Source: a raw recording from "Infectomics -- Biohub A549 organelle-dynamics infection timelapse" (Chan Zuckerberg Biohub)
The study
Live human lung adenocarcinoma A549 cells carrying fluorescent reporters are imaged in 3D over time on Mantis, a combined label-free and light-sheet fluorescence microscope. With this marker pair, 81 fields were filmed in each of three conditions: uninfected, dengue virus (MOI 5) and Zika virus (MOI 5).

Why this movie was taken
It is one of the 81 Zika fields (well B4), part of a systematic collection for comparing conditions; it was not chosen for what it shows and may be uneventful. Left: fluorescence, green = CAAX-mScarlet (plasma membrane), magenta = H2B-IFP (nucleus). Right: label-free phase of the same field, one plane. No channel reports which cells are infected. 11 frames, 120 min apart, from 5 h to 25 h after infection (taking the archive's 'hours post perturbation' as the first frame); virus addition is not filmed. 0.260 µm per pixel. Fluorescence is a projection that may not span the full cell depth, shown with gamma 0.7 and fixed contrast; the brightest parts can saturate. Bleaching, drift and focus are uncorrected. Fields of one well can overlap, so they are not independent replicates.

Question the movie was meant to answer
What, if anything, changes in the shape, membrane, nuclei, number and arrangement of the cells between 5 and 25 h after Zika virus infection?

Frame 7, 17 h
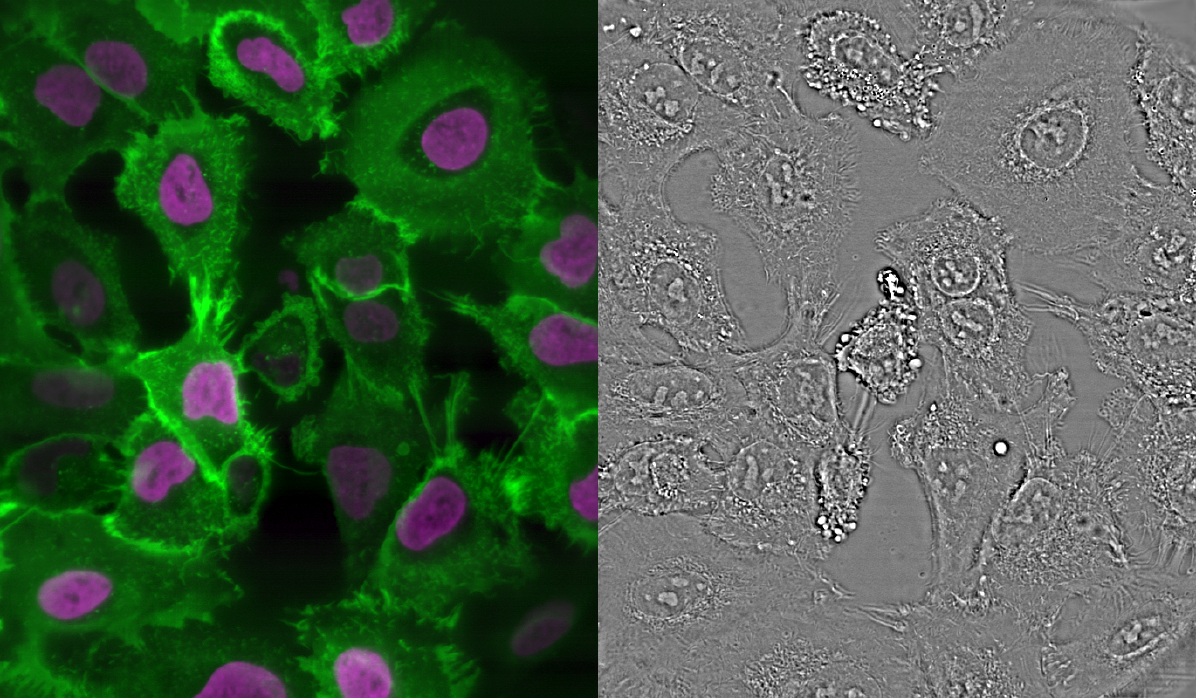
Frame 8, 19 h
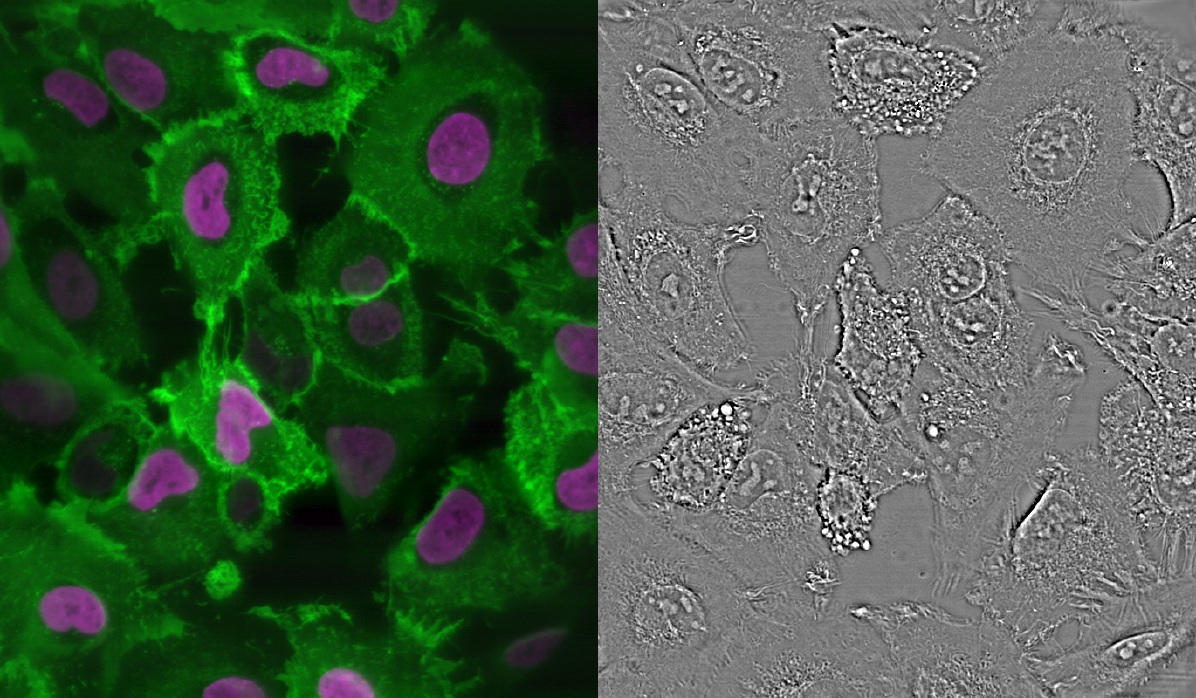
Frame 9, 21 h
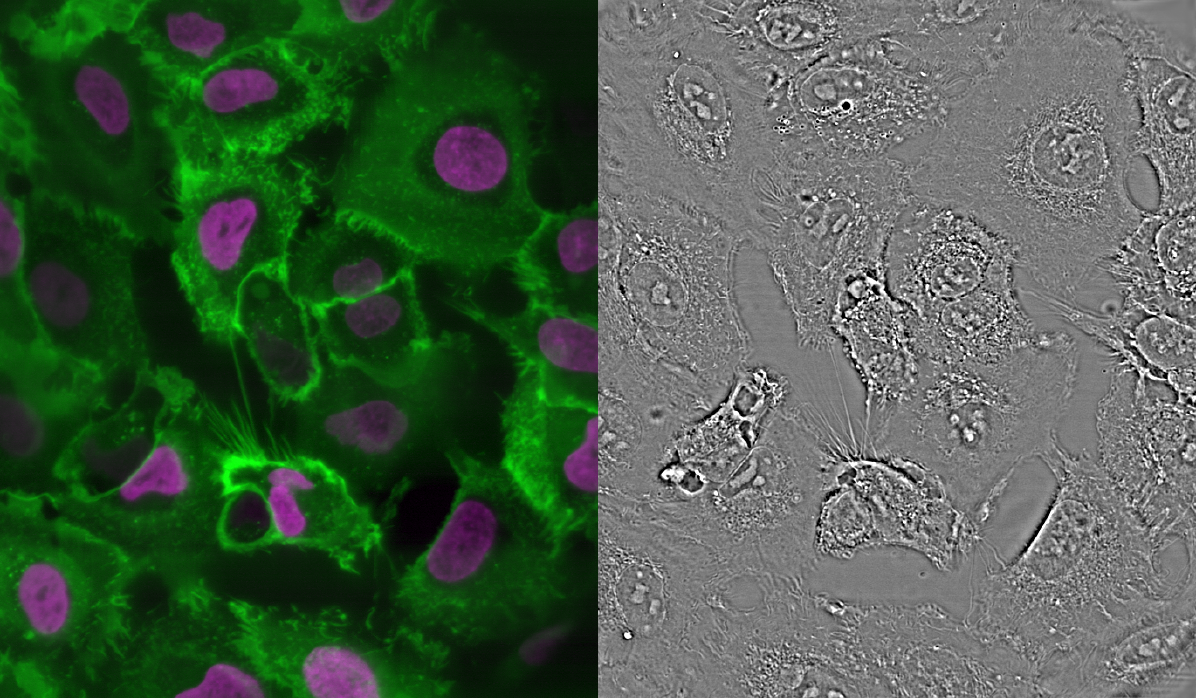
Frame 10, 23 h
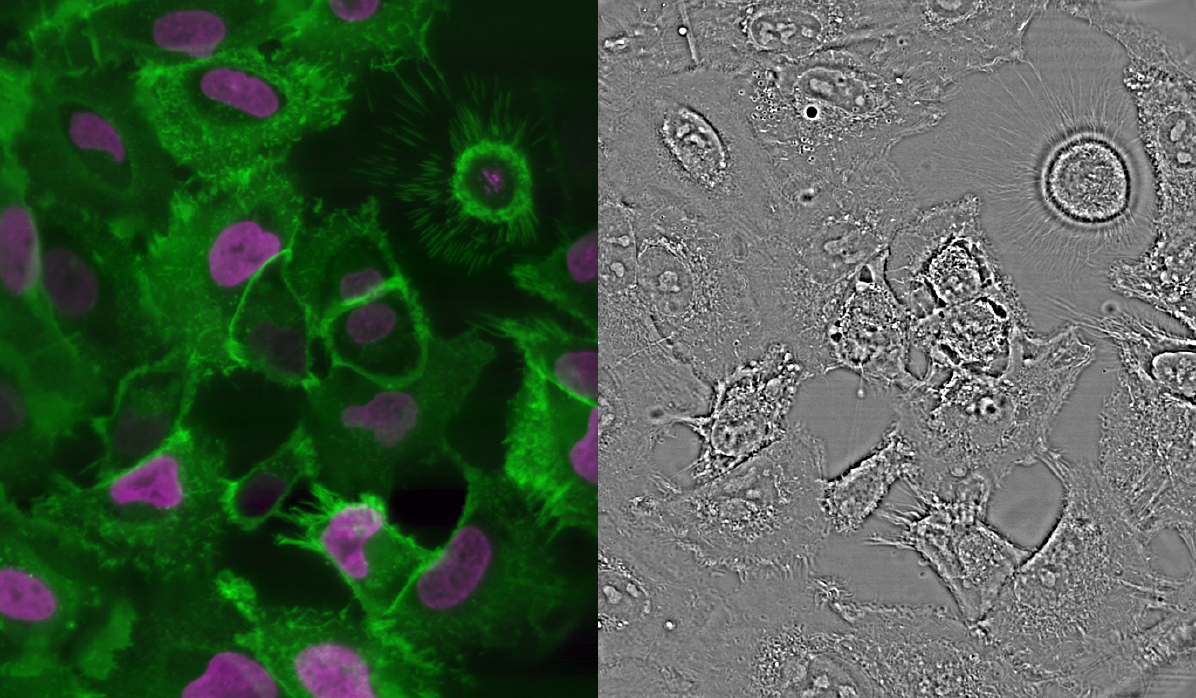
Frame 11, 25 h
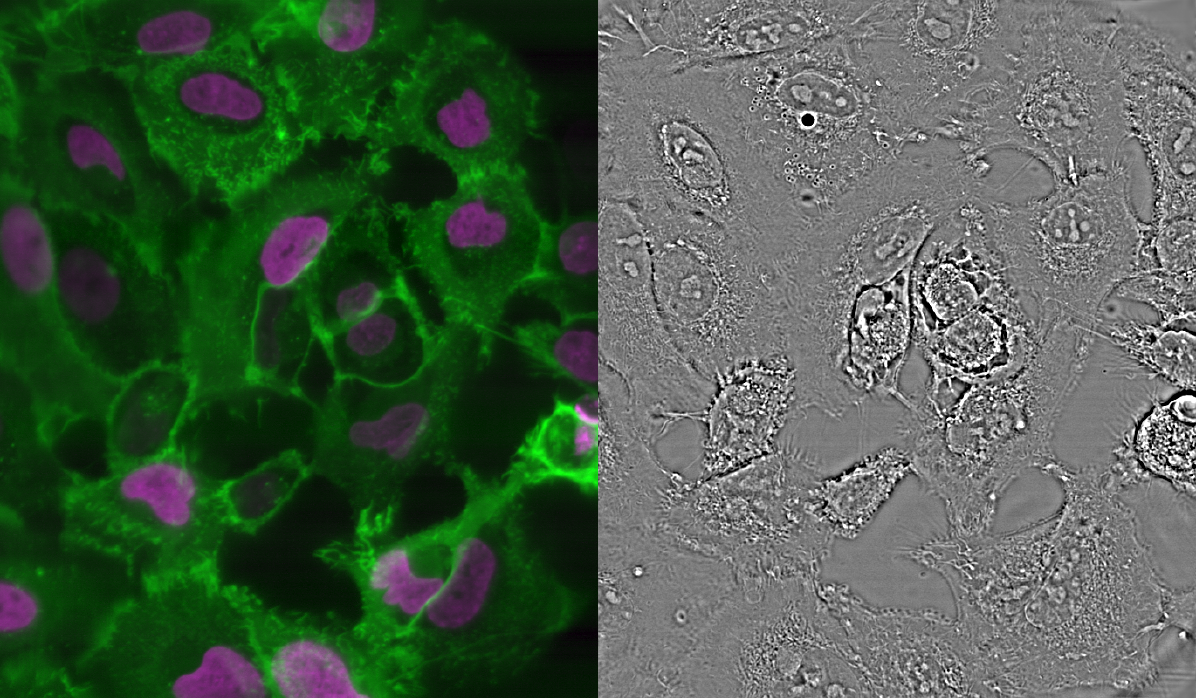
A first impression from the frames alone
Late granular, refractile state is confined to a patchy subset of cells, mostly those with the faintest H2B. Seen: by 23-25 h several faint-H2B cells and the dim sisters are coarse and refractile in phase with intact nuclei. Adjacent brighter-H2B cells stay flat and smooth, and one divides. Known: at a nominal MOI of 5, Poisson statistics predict that nearly every cell receives virus if all cells are equally susceptible, so patchiness needs another source of variation. Inference: cells may differ in productive infection, interferon response or tolerance, and low reporter level may mark a susceptible lineage or reduced host synthesis. The faint level precedes the roughness by many hours in several cells, which favours a pre-existing state over shutoff. Some dim cells stay smooth, so the link is loose.

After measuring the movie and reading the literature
Late grainy Zika-field cells: few dim families
In this one Zika-exposed field about four of the six or seven faint-label interphase cells look coarse and bright-edged by 23-25 h while none of the fully visible brighter cells do, but they come from only two or three cell families and the link does not clearly repeat in two other Zika fields.

Nothing here shows which cells were infected, each condition is one well, and scoring was not blinded, so cause is untested.

By the last hours several compact cells in this Zika field are coarse and bright-edged in phase while flat neighbours are not, and one flat bright-H2B cell rounds into mitosis at 23 h. The association with faint H2B is real in this field: rank correlation -0.70 at 23 h and -0.68 at 25 h. About 4/6 and 4/7 dim interphase cells are rough, against 0/8 and 0/10 brighter, fully visible ones; but bright edge cells include rough ones (2/8 and 3/8).

Its meaning shrinks on inspection. The sisters come from one 7 h mitosis of an already dim mother. Two of the three faintest cells probably come from one division between 15 and 17 h. So two or three families of four or five dim ones carry the signal. A dimmer cell stays flat to 25 h, and a bright cell is beaded from 9 to 19 h and then recovers. Dim nuclei are also smaller, which carries part of the link.

The first reader was right that faintness comes first: sister H2B falls only 15-21% between 9 and 25 h, and roughening starts at 21-23 h. This argues against viral shut-off, but does not make low label a marker of susceptibility. In two other Zika fields the raw counts look like a repeat, 11/17 dim against 11/51 others, and a size filter does not remove this. By eye those 11 objects are one compact live cell counted four times, one mitotic cell and six dying or debris bodies. Large dim cells there are smooth. Dengue shows no link (1/11 vs 6/28), uninfected none at the main cut (0/9 vs 2/81), though at looser cuts uninfected dim cells also look rougher, which favours cell geometry.

Rough objects as such are commoner late in the three Zika fields (33/102) than in two uninfected (2/90) and one dengue (7/39), but the gap narrows at a looser cut (50/102, 33/90, 17/39). Calling this Zika damage is inference, though patchy damage in infected A549 cells is known, as is variation in viral RNA between cells.

Phase is a single plane, so cell height contributes; the fluorescence projection could underestimate H2B in tall cells, but the sisters were dim while still flat.

The best account is late compaction or damage falling on a few related low-reporter families. A heritable susceptible state is possible but unlikely. The record has no paper. The test is antigen and interferon-protein staining after tracking many lineages in replicate wells.

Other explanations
1. Geometry (small, tall or crowded cells look rough in one phase plane), as main cause: about 20%. For: area-roughness rho -0.74 at 23 h in the main field and -0.33 to -0.60 in uninfected fields at 23-25 h; at the >38 cut 5/9 dim vs 28/81 other uninfected objects are rough. Against: at 25 h in the main field H2B outlasts area.
2. Low reporter marks a susceptible lineage or weak interferon state: about 10%. For: faintness first; residual correlation after area. Against: dimmer flat cell, beaded bright cell, rough bright edge cell, no clear repeat. No virus or interferon readout.
3. Viral shut-off dims H2B: about 3%. Against: the cells were dim before roughness; sister H2B fell 15-21% from 9 to 25 h, while a bright neighbour fell about 31%.
4. Ordinary post-mitotic or granular A549 behaviour: about 5% as sole cause. For: blebby look right after a probable division; a beaded cell at 5 h in an uninfected field by eye. Against: the cells stay coarse for 8 h, and the sisters roughen 12-14 h after mitosis.
5. Imaging artefact as sole cause: about 2%. Roughness is from one phase plane, not a projection, so height and focus matter, but flat neighbours share that plane and field medians rise only slightly in all movies. The fluorescence projection may miss depth and could dim H2B in tall cells; the sisters were already dim while flat at 9-17 h. Gamma was inverted; bleaching occurs in all movies. Horizontal shading bands are visible and were not corrected.

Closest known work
PMC5850402 (opened) is nearest: live A549 cells with a cleavable Zika reporter at MOI 10; more than half of reporter-positive cells die within 16 h of reporter translocation, reporter-negative cells in the same culture rarely do. Same: patchy Zika damage cell by cell in live A549, scored by morphology. Differs: it has an infection readout; the passages I read do not mention nuclear label level. What is left as new here is only the association with dim H2B in one field, which does not clearly repeat.
PMC5826272 (opened): wide cell-to-cell variation in dengue RNA in Huh7, and a Zika time course; discusses pre-existing permissive state versus consequence. Differs: sequencing, other cell line.
PMC9640912 (opened): live single-cell dengue protease and ER reporter in U2OS.
PMC9431523 (opened): bulk impedance kinetics of Zika damage in A549.
PMC7349056 (opened): RIG-I-dependent interferon protects Zika-infected A549 from apoptosis; bulk.
PMC10850087 (not opened, abstract): sister cells used to trace pre-existing states; drug and NK-cell treatment, not virus.

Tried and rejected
Shut-off as cause of dimness: unlikely, dimness comes first. CAAX as predictor: late rho -0.35 and -0.24 in the main field, mixed signs elsewhere. Replication in two other Zika fields: the raw counts (11/17 vs 11/51) favoured the finding, and so did a size/shape filter (7/12 vs 10/47); I rejected them only on unblinded inspection of overlays. The size filter does not remove a two-lobed cell split in two. Automated tracks switch cells for the faint trio before 17 h and for one of them before 23 h; those values were not used and the lineage was read by eye. Cuts 38-50 keep the dim-over-rest order in Zika, but at 38 and 42 it also appears in uninfected fields (5/9 vs 28/81; 3/9 vs 9/81), against infection specificity.

